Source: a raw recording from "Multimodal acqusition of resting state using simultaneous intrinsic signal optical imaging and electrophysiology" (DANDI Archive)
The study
The authors recorded the sensorimotor cortex of two anaesthetised squirrel monkeys at rest, over 35 sessions, imaging the cortical surface while a 32-channel linear electrode array recorded local neural activity.

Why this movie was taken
It is one recording of that collection, made so that spontaneous blood-related fluctuations can be compared with neural activity; it was not chosen for any event. Adult male monkey W, 6 years old, array in a somatosensory site, no stimulus. There is no dye: 630 nm light reflected from the surface is measured, and single cells are not resolved. Left panel: a still reference photo of the surface vessels, repeated in every frame. Right panel: reflectance change (dR/R); mid-gray is none, darker usually means more deoxygenated haemoglobin, brighter less. Contrast is fixed, black -0.048% to white +0.048%. Harsh black-and-white speckle is likely glare, the electrode or noise. The clip covers 0 to 159 s in 160 frames, 1 s apart, each averaging two raw frames taken at 2 Hz (raw frames 484-803 of 1810). The data were already processed, apparently filtered to slow fluctuations, then lightly smoothed; no motion correction was added. Scale is not recorded; the view may be rotated or mirrored. The electrical recording is not shown.

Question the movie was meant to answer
Does surface reflectance change spontaneously at rest, and if so where, how and over what time?

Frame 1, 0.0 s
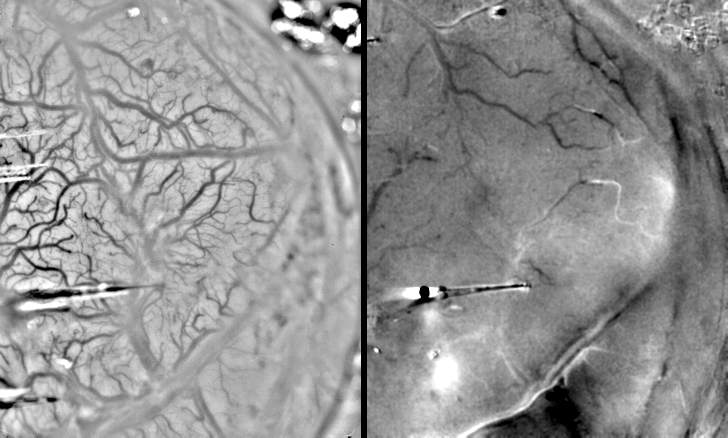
This is the living sensorimotor cortex of an anaesthetised squirrel monkey, a sheet of neurons and glia fed by arteries on its surface and drained by veins, with an electrode array entering a somatosensory site. Active neurons raise oxygen demand. In other cortical work, they and neighbouring astrocytes also signal arteriolar smooth muscle to relax, and the extra inflow washes deoxyhaemoglobin out of capillaries and veins. Arterioles also oscillate on their own (vasomotion), so blood can fluctuate without a stimulus. At 630 nm deoxyhaemoglobin absorbs far more than oxyhaemoglobin, so reflectance mainly follows deoxygenated blood, with some contribution from blood volume. The recording asks how this balance drifts at rest.

Oxygenation is already uneven. A branching vessel tree far from the electrode tip is darker than its baseline, suggesting more deoxygenated blood or a wider column of it. A vein running from near the tip toward the cortical margin is brighter at its tip end and along its margin branch, but near baseline along its middle; the tissue at that margin is bright too. Most parenchyma sits near baseline. The large vessel along the lower border carries parallel bright and dark streaks, which could be unmixed streams from different tributaries, a calibre change or slight brain movement. The intense spot below the electrode may be glare, and one frame cannot link any of this to neural activity.

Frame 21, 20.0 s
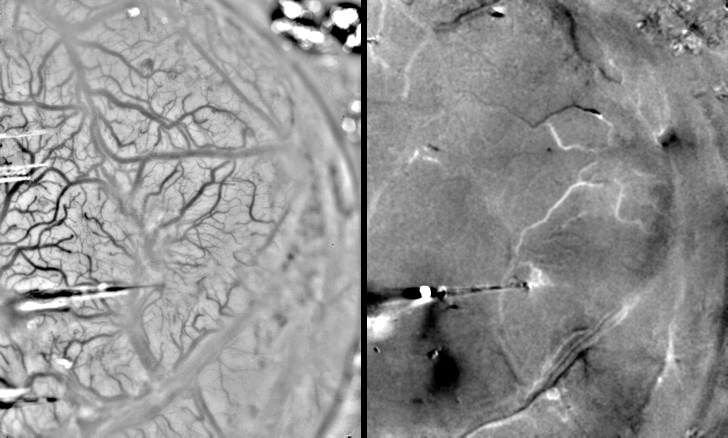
The veins near the electrode go through a swing in blood oxygenation or volume with no stimulus. The trunk leading away from the tip, probably a vein because it absorbs strongly in the reference photograph, is bright only at its tip end and margin branch at the start. It darkens within about 3 s, is darkest at 5-7 s and is bright again by 17 s. Its fine tributaries darken later and are still dark at 13 s, while the tuft at the tip darkens about 1.5 s after the trunk, then turns bright by 20 s. This probably reflects deoxyhaemoglobin building up and then being washed out by fresher inflow, though a change in vein calibre would look similar.

The tissue at the margin does not follow. It is brightest around 7 s, when the veins are darkest, then falls below baseline, and farther along the margin another patch turns intensely dark from 12 s. Vessels and parenchyma therefore follow different time courses rather than one shared swing. Opposite signs alone prove less, because the average of the whole field stays nearly flat, as if it had been removed in processing. Vasomotion or a neural fluctuation could drive this, and the slow filter may shape its timing.

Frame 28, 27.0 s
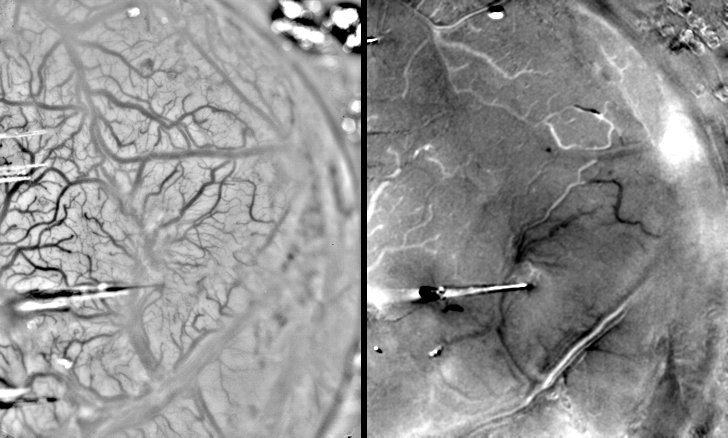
The cortex now splits into venous territories moving in opposite directions. Beside the electrode tip, fine tributaries darken by 22 s, and by 24 s their collecting veins, a branch toward the margin and the vessel running to the large border vessel have also darkened, together with a feeder that joins it from behind the electrode; the tissue between them dims more weakly. These probably carry more deoxyhaemoglobin again, as around 7 s, though two dark phases do not establish a rhythm. The trunk itself still has a bright core at 27 s, so the earlier trunk-before-tributary order does not repeat.

Meanwhile, the vein trees behind the electrode and far from its tip brighten, suggesting fresher blood or less blood volume. Local arteriolar tone or neural demand could set these territories out of phase. A systemic swing is not excluded, since the field average seems to have been removed, but it would not by itself explain phase relations that keep changing between the same veins. The border vessel's bright core and dark flanks may be separate streams, with some movement still possible. The intense margin patch was dark at 12-20 s and is now bright, so it is not fixed glare.

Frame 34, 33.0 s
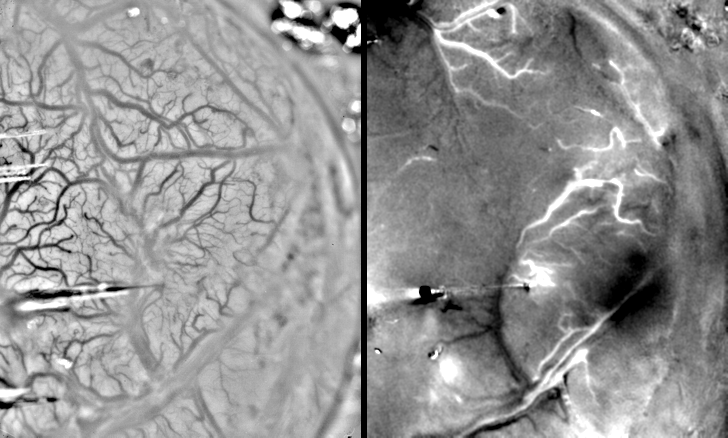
The veins beside the electrode tip flip from deoxygenated to fresher blood, probably as increased inflow washes deoxyhaemoglobin out, though narrowing veins would also brighten. The trunk's bright core widens first, from its margin end toward the tip over about 3 s; the branch toward the margin, dark at 28 s, fades at 29 s and is bright by 31 s. The parallel tributary and the tuft at the tip follow, strongest by 33 s. The vessel from the tip to the border vessel stays dark, and so do the feeders that join it from behind the electrode, which probably help to keep it so; drainage remains divided even here.

Tissue near the margin does the opposite: from about 29 s a diffuse dark patch deepens around the far end of the border vessel. Its blurred outline suggests a capillary-bed change, either more oxygen extraction, perhaps from local neural activity, or more blood volume. Without the electrical trace these cannot be separated.

Veins behind the electrode return toward baseline, while the far tree brightens further. The intense margin patch largely fades by 30 s.

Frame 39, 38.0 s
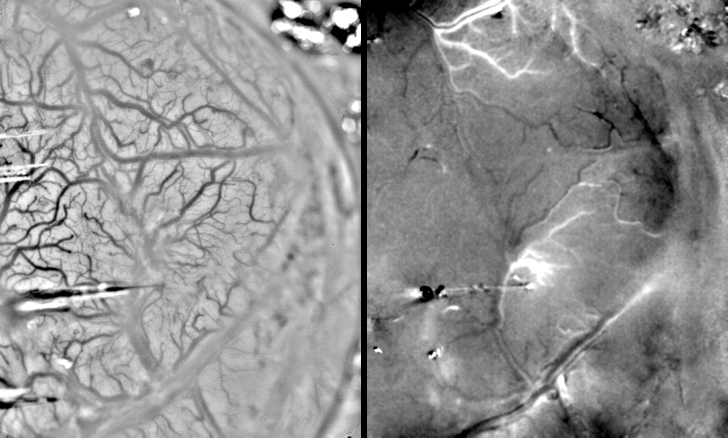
The low-oxygen (or blood-rich) territory shifts to another part of the cortical margin. The dark tissue around the far end of the border vessel recovers by about 37 s, while from 35 s a second patch deepens beyond the branch toward the margin. The two coexist for a while, so this looks more like neighbouring capillary beds changing in turn than one patch travelling. Small veins near the new patch flip too: one begins darkening at 35 s, and its neighbours and the vein at the margin follow by 38 s. Here tissue and veins change together, as expected if more deoxygenated blood is leaving that bed, though greater blood volume would also fit.

The trunk's fresher phase ends, its bright core thinning after 35 s. The tuft at the electrode tip stays bright, and a bright line grows down one side of the vessel toward the border vessel, while the other side stays dark. Each side matches the vein that enters there: the bright one continues from the tuft, the dark one from feeders behind the electrode that are still dark. Two unmixed streams therefore probably share this vein; movement would not easily pair each side with its own inlet. The far tree stays bright, so the changes remain local.

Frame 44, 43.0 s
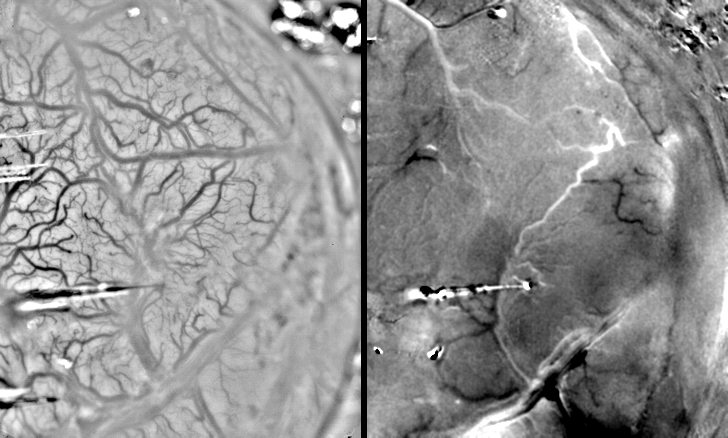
A pulse of fresher blood appears to be draining down the trunk vein toward the electrode. Brightness starts in the trunk's small tributaries near the margin at about 40 s, joins the trunk by 41 s and reaches almost to the tip by 43 s. That order suggests flow runs from margin to tip, although staggered changes in vein calibre could look similar.

The bed at the margin now shows capillary tissue leading its vein. Its branch was still bright at 38 s inside dark tissue, then darkens from 39 s and is strongly dark by 41-42 s, while the tissue recovers and its outer edge turns bright. This fits deoxygenated blood leaving the capillaries and collecting in the vein, so my note that tissue and veins change together there was too simple.

The tuft at the tip loses its fresher blood by 41 s, and the tissue between it and the border vessel dims, perhaps the next bed to extract more oxygen or fill with blood. In the far tree, the side branches fade as the main stem brightens, again consistent with drainage downstream.

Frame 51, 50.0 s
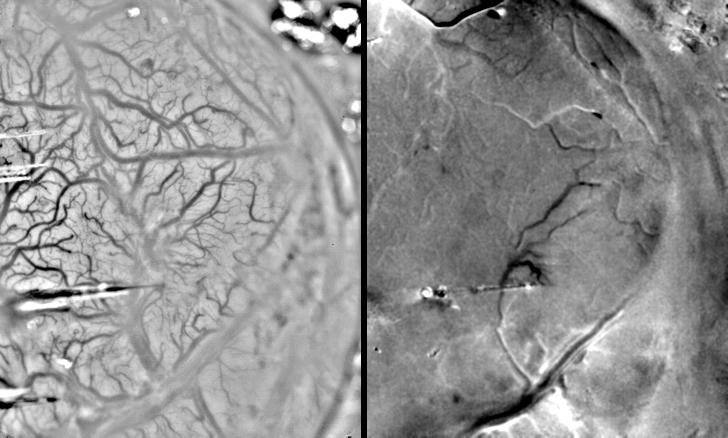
The veins at the electrode tip flip from fresher to more deoxygenated blood, or to greater blood volume. The trunk stays bright until 46 s, is near baseline by 48 s and is strongly dark along its tip half by 50 s; its margin end darkens last, so this change does not start upstream. The tuft darkens over the same seconds, and darkness then extends into the upper part of its vessel toward the border vessel, along one side, suggesting drainage in that direction. The tissue between tip and border vessel was darkest around 44-46 s and recovers as these veins darken, so here tissue changed first.

The bed at the margin shows the opposite phase: its outer tissue was already bright when the branch was dark, and the branch now fades only to about baseline by 48-50 s, so that fresher blood does not visibly reach it. Meanwhile veins behind the electrode return toward baseline, while tissue and small veins beyond the far tree darken.

The electrode's own contrast shrinks as well, so slight movement may contribute to paired edges, but not easily to this sequence along branching veins.

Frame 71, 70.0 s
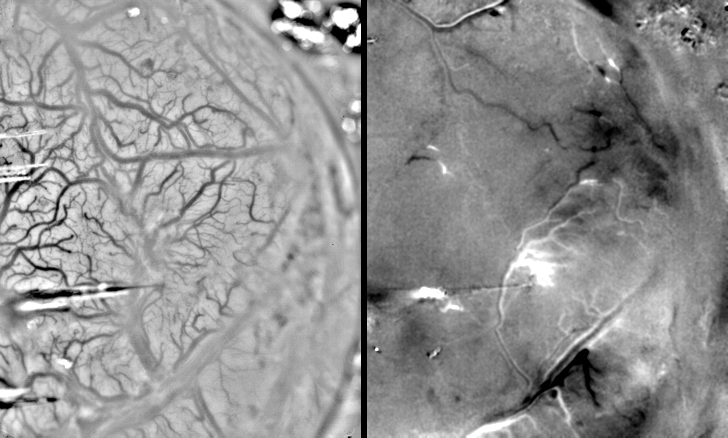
The vein network at the electrode tip turns from deoxygenated (or blood-rich) to fresher. Its tuft stays dark through 63 s, brightens by 67 s, and is intense by 70 s, when the vessel to the border vessel has also brightened. This again suggests drainage from the tuft, though narrowing veins would look similar. While the tuft is still dark, at 61-63 s, the connecting vessel carries a dark stream on the tip side and a bright one on the side where bright feeders enter from behind the electrode, so its blood is poorly mixed. The trunk's near-tip segment and tributaries brighten too, while its margin end stays dark within newly darkened tissue. Earlier, darkness had reached the margin branches after the trunk itself, so my margin-to-tip pulse is not a general pattern; tributaries with separate timing probably set the trunk's colour.

Beyond the border vessel, an outlying tissue patch is darkest around 55 s and a vein tree turns dark only at 66 s. That gap of about 10 s looks too long for simple passage from capillaries to vein, and the tissue beside the tree brightens with it at 60-64 s, so separate beds changing in turn fit better. Beyond the far tree, tissue dark at 50 s is followed by strongly dark veins at 57-60 s, with the same uncertainty.

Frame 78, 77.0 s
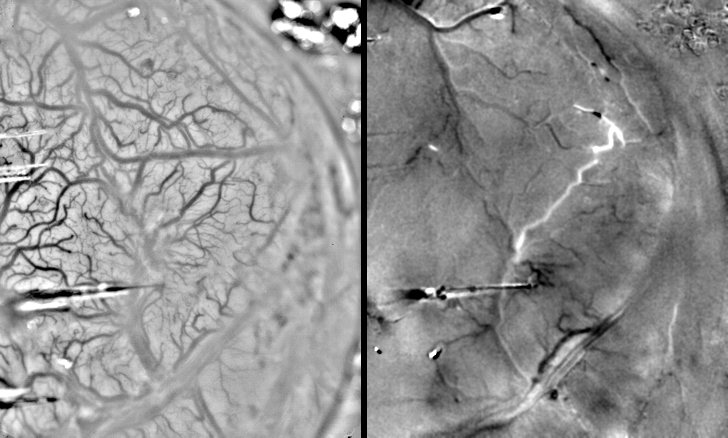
The veins near the electrode swap roles: the trunk fills with fresher blood along its whole length while the tuft at the tip turns deoxygenated, or blood-rich. The trunk's brightness spreads from the tip outward, half-developed near the tip at 69 s, midway at 70-71 s and at the margin end at 72-74 s, and intense there by 77 s. That runs against the drainage suggested at 40-43 s, so it cannot be a pulse carried downstream; inlets that freshen one after another, or calibre changes, fit better. The tuft fades from 74 s and is dark by 77 s, as fine veins across the tissue toward the margin also darken. The vessel to the border vessel dims over the same seconds but keeps a bright stream, probably because it receives the trunk's fresh blood as well as darker blood from the tuft and from feeders behind the electrode.

At the trunk's margin end, tissue and veins were dark together and recovered together, so tissue leading veins is not universal here. Beyond the border vessel the dark vein tree fades, while small veins on its other side turn dark.

The electrode's contrast reverses between 72 and 74 s, so some movement is possible then, but it would not easily explain the single-signed brightening of the trunk.

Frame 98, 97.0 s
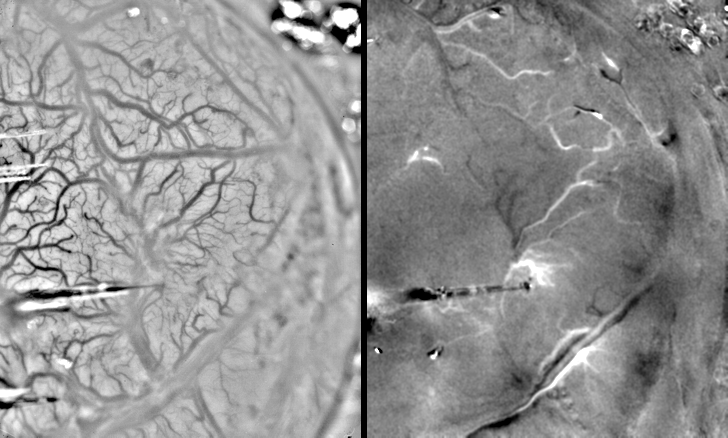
The veins converging at the electrode tip pass a wave of deoxygenated blood, or greater blood volume, toward the border vessel, and fresher blood follows. The tuft is darkest near 80 s while the trunk is still bright. The trunk fades by 87 s as fine tributaries beside it darken; by 90 s these feed a dark column along the whole connecting vessel. At 94 s the tuft and a trunk branch are already bright but the connecting vessel is still dark, and by 97 s its tip end has brightened ahead of its far end. This supports drainage toward the border vessel, but several tributaries set its colour, so my earlier attribution to the tuft alone was too simple.

Near the border vessel's far end, tissue brightens by 87 s and fades by 94 s, perhaps after a local inflow increase. Beyond that vessel, tissue dark at 80-84 s precedes a vein tree that darkens from about 85 s, is black at 88-94 s and turns bright by 97 s, so here tissue does change before its vein. At 90 s the tree's dark blood continues as a dark stream down its own side of the border vessel, beside brighter ones, so those streaks are probably inflows that have not mixed. The far tree darkens by 87-90 s and partly brightens by 97 s.

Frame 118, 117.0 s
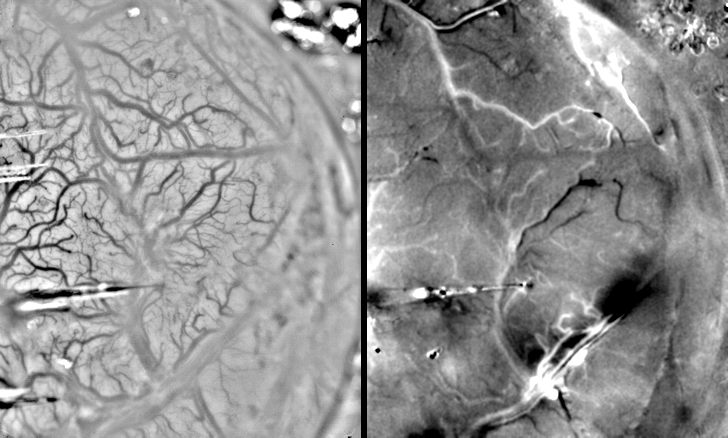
The cortex between the electrode tip and the border vessel goes through the strongest tissue swing so far, probably from deoxygenated blood or greater blood volume in its capillary bed. A faint patch near the border vessel's far end at 107 s becomes a dark band along that vessel by 110 s. By 117 s the far-end patch is still intense, while the part nearer the connecting vessel has partly recovered. Winding small vessels there, partly dark at 107 s, are bright by 117 s within still-dark tissue; they may be veins still carrying fresher blood, or vessels that have narrowed.

The tip's veins pass another dark wave: the connecting vessel is dark at 104 s, then bright by 117 s even though the trunk has turned dark, from its middle outward. Bright tributaries behind the trunk probably supply the connecting vessel, supporting mixed drainage. Beyond the border vessel, the outer vein tree is dark at 102-107 s; tissue brightens by 104-107 s and the vein only by 112-114 s, so tissue again changes first there. In the far tree, one branch darkens as its neighbour brightens, so control is finer than whole territories.

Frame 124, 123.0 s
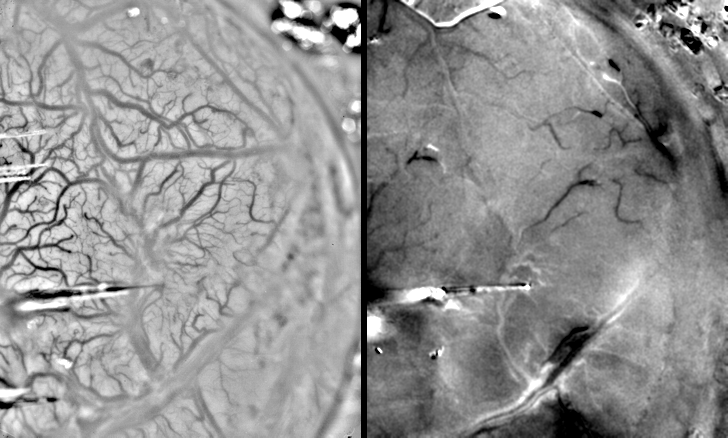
The capillary bed at the border vessel's far end recovers quickly, probably as increased inflow or reduced oxygen demand lowers its deoxyhaemoglobin; a fall in blood volume would look similar. Its dark patch shrinks from 118 s, is nearly gone by 121 s and has turned bright by 123 s. This overshoot could be real excess inflow, but the slow-fluctuation filter can also produce a rebound. At the same time a strip farther along the border vessel, toward the connecting vessel, deepens and is darkest at 122-123 s, so the dark phase passes from one stretch of that vessel to the next rather than simply ending. Its bright winding vessels fade, and darkness now covers part of the border vessel, either because blood from the far bed has drained downstream or because that neighbouring bed takes its turn.

The trunk's dark branches fade gradually while the tuft at the tip brightens from 120 s. The far tree does the reverse: its bright branch fades by 121 s and its tributaries darken near the margin, as do veins behind the electrode, keeping the territories out of phase.

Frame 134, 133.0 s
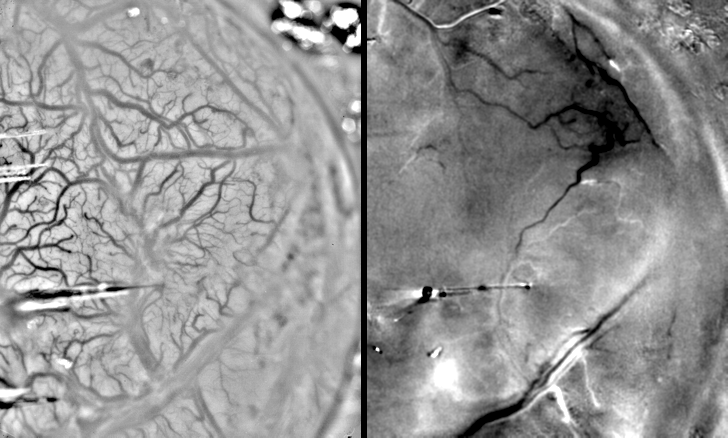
Deoxygenated blood, or greater blood volume, passes through the bed at the cortical margin beside the far tree and then appears in its veins. The tissue patch is intense by 125-126 s and shrinks from 128 s. The adjoining veins darken abruptly by 130 s and are thick and strongly dark by 133 s, when the patch has gone. Here tissue does change before veins, although tissue around the veins is dim by then.

The darkness continues across the broad vessel into the trunk and deepens toward the electrode tip within about 2 s, probably marking drainage that way. The far tree and trunk therefore seem to share an outflow, so I separated these territories too sharply. Their independence lies upstream: where the dark vein meets the trunk, the neighbouring margin branch, dark until 128 s, turns bright by 130 s and brightens farther outward by 133 s.

The connecting vessel again carries two streams: at 123-127 s the side fed from behind the electrode is slightly dark while the tip side is bright, and by 133 s both are faintly bright, before the trunk's new dark blood has visibly reached it. Brightness at the border vessel's far end outlasts the patch's recovery, then fades.

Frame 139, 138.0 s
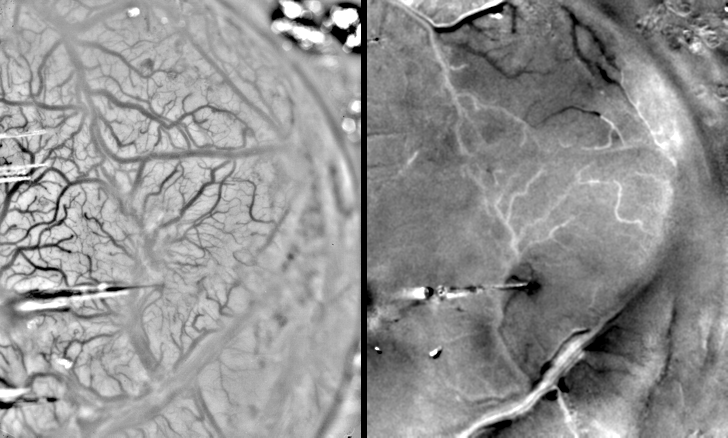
Fresher blood, or less blood volume, replaces the dark phase in the trunk and the veins it shares with the far tree. Tissue at the margin beside them is clearly bright by 135 s, while those veins are still black; their margin-side branches turn bright only at 137-138 s, again fitting tissue leading veins. The far tree's more distant branches stay dark, so the washout probably starts in one part of its bed.

The trunk pales by 136 s, before the veins feeding it have cleared, and is bright by 138 s. Its darkness never visibly enters the connecting vessel, perhaps because bright tributaries near the tip dilute it; simple drainage delay is therefore less secure than I implied.

The tuft goes the other way, darkening from about 135 s and sending a dark thread beside the still-bright connecting vessel, probably unmixed streams. Tissue along the border vessel's far end also darkens. That vessel's abrupt change to a bright core could partly be movement.

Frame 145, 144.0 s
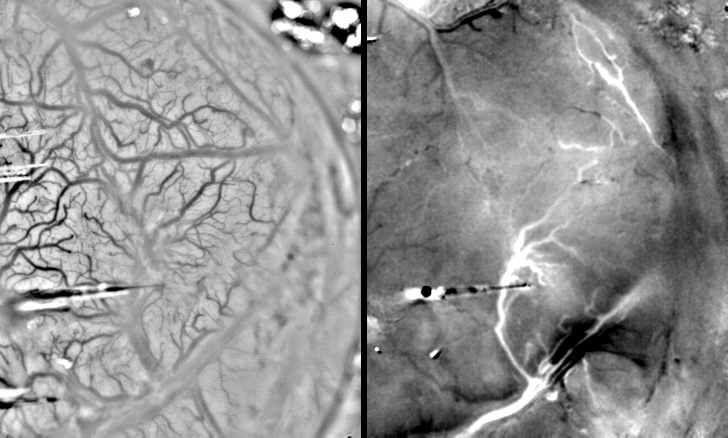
Fresher blood, or less blood volume, fills the trunk first and reaches the tip's other veins only after a pause. The trunk is intensely bright by 140-141 s, while the tuft is still dark; the tuft's fine veins and the connecting vessel then turn bright together from about 142 s and are intense by 144 s. The trunk brightened along its whole length within about 1 s, so a further 4 s at the tip is not a steady pulse moving downstream. The connecting vessel brightens with the tuft and on its tip side first, so the tuft's bed probably freshened later and dominates this stream; the border vessel downstream was already bright. Simple drainage delay therefore remains insecure. Meanwhile the trunk's margin branches fade and the bright tissue feeding them returns toward baseline.

The dark vein pair farther along the margin flips too: brightness begins next to the formerly bright tissue at about 140 s and extends away from it by 144 s, perhaps showing a separate outlet.

Tissue between tip and border vessel recovers, but an intense dark patch develops across and beyond the border vessel. This may be deoxygenated blood or greater volume, and within the vessel dark and bright streaks run side by side, probably separate inflows.

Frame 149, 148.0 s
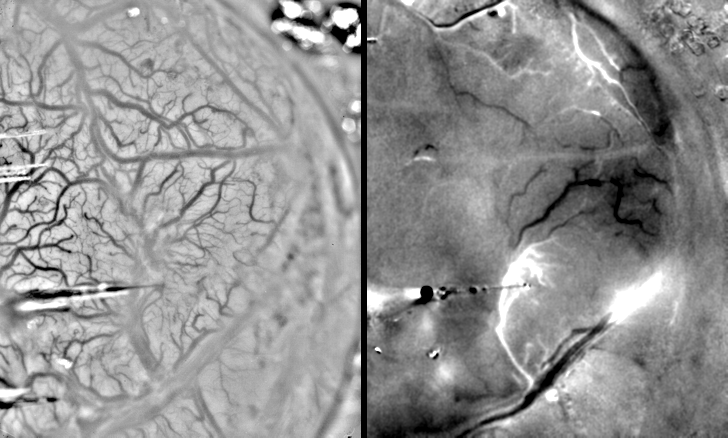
The trunk takes in a new wave of deoxygenated blood, or greater blood volume, right behind the fresh one. Its tributaries at the margin begin darkening at 145 s, and the darkness thickens and runs down the trunk to just short of the bright tuft by 148 s. The tuft and connecting vessel still carry fresher blood, thinning slightly, so the two phases sit end to end along one drainage path. The bed around the tributaries dims with them or slightly later, so tissue does not lead veins here.

The border vessel's far end brightens and spreads into a broad patch, perhaps from local inflow, while the dark tissue beside that vessel clears. Downstream, the vessel turns from bright to dark between 145 and 148 s, plausibly as blood from the formerly dark bed drains into it; its long parallel streaks are more like separate streams than the paired edges of movement. The far tree's stem also darkens, and tissue outside the bright margin veins darkens as the outer vein fades.

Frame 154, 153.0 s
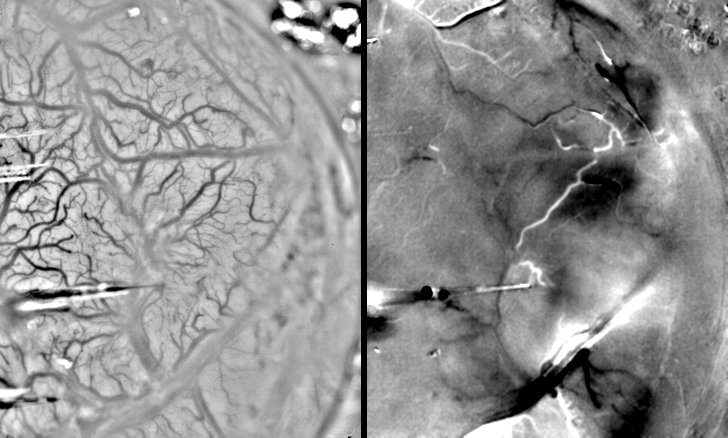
The trunk swaps deoxygenated (or volume-rich) blood for fresher blood within about 4 s. A bright thread enters its dark margin end at 150 s, runs down inside the still-dark vessel, and fills it almost to the tuft by 153 s. Bright small veins from the far-tree side join it across the broad vessel, again suggesting a shared outflow and streams that stay unmixed. Meanwhile the bed on the trunk's other side becomes an intense dark tissue patch by 150 s, after its veins had darkened, so tissue does not always lead veins. Its own branch stays dark where it meets the bright trunk.

The connecting vessel fades to slightly dark. Feeders joining it from behind the electrode are dark at 150-153 s and probably contribute, along with the tail of the trunk's dark phase; the tuft shrinks to a bright arc.

In the outer margin bed, tissue deepens before its veins blacken from 150 s. Beyond the border vessel, tissue darkens from about 149 s and a vein tree follows from 150 s, first visible near its junction. From there a black stream runs down that side of the border vessel while the opposite side stays bright, which fits unmixed inflow better than movement.

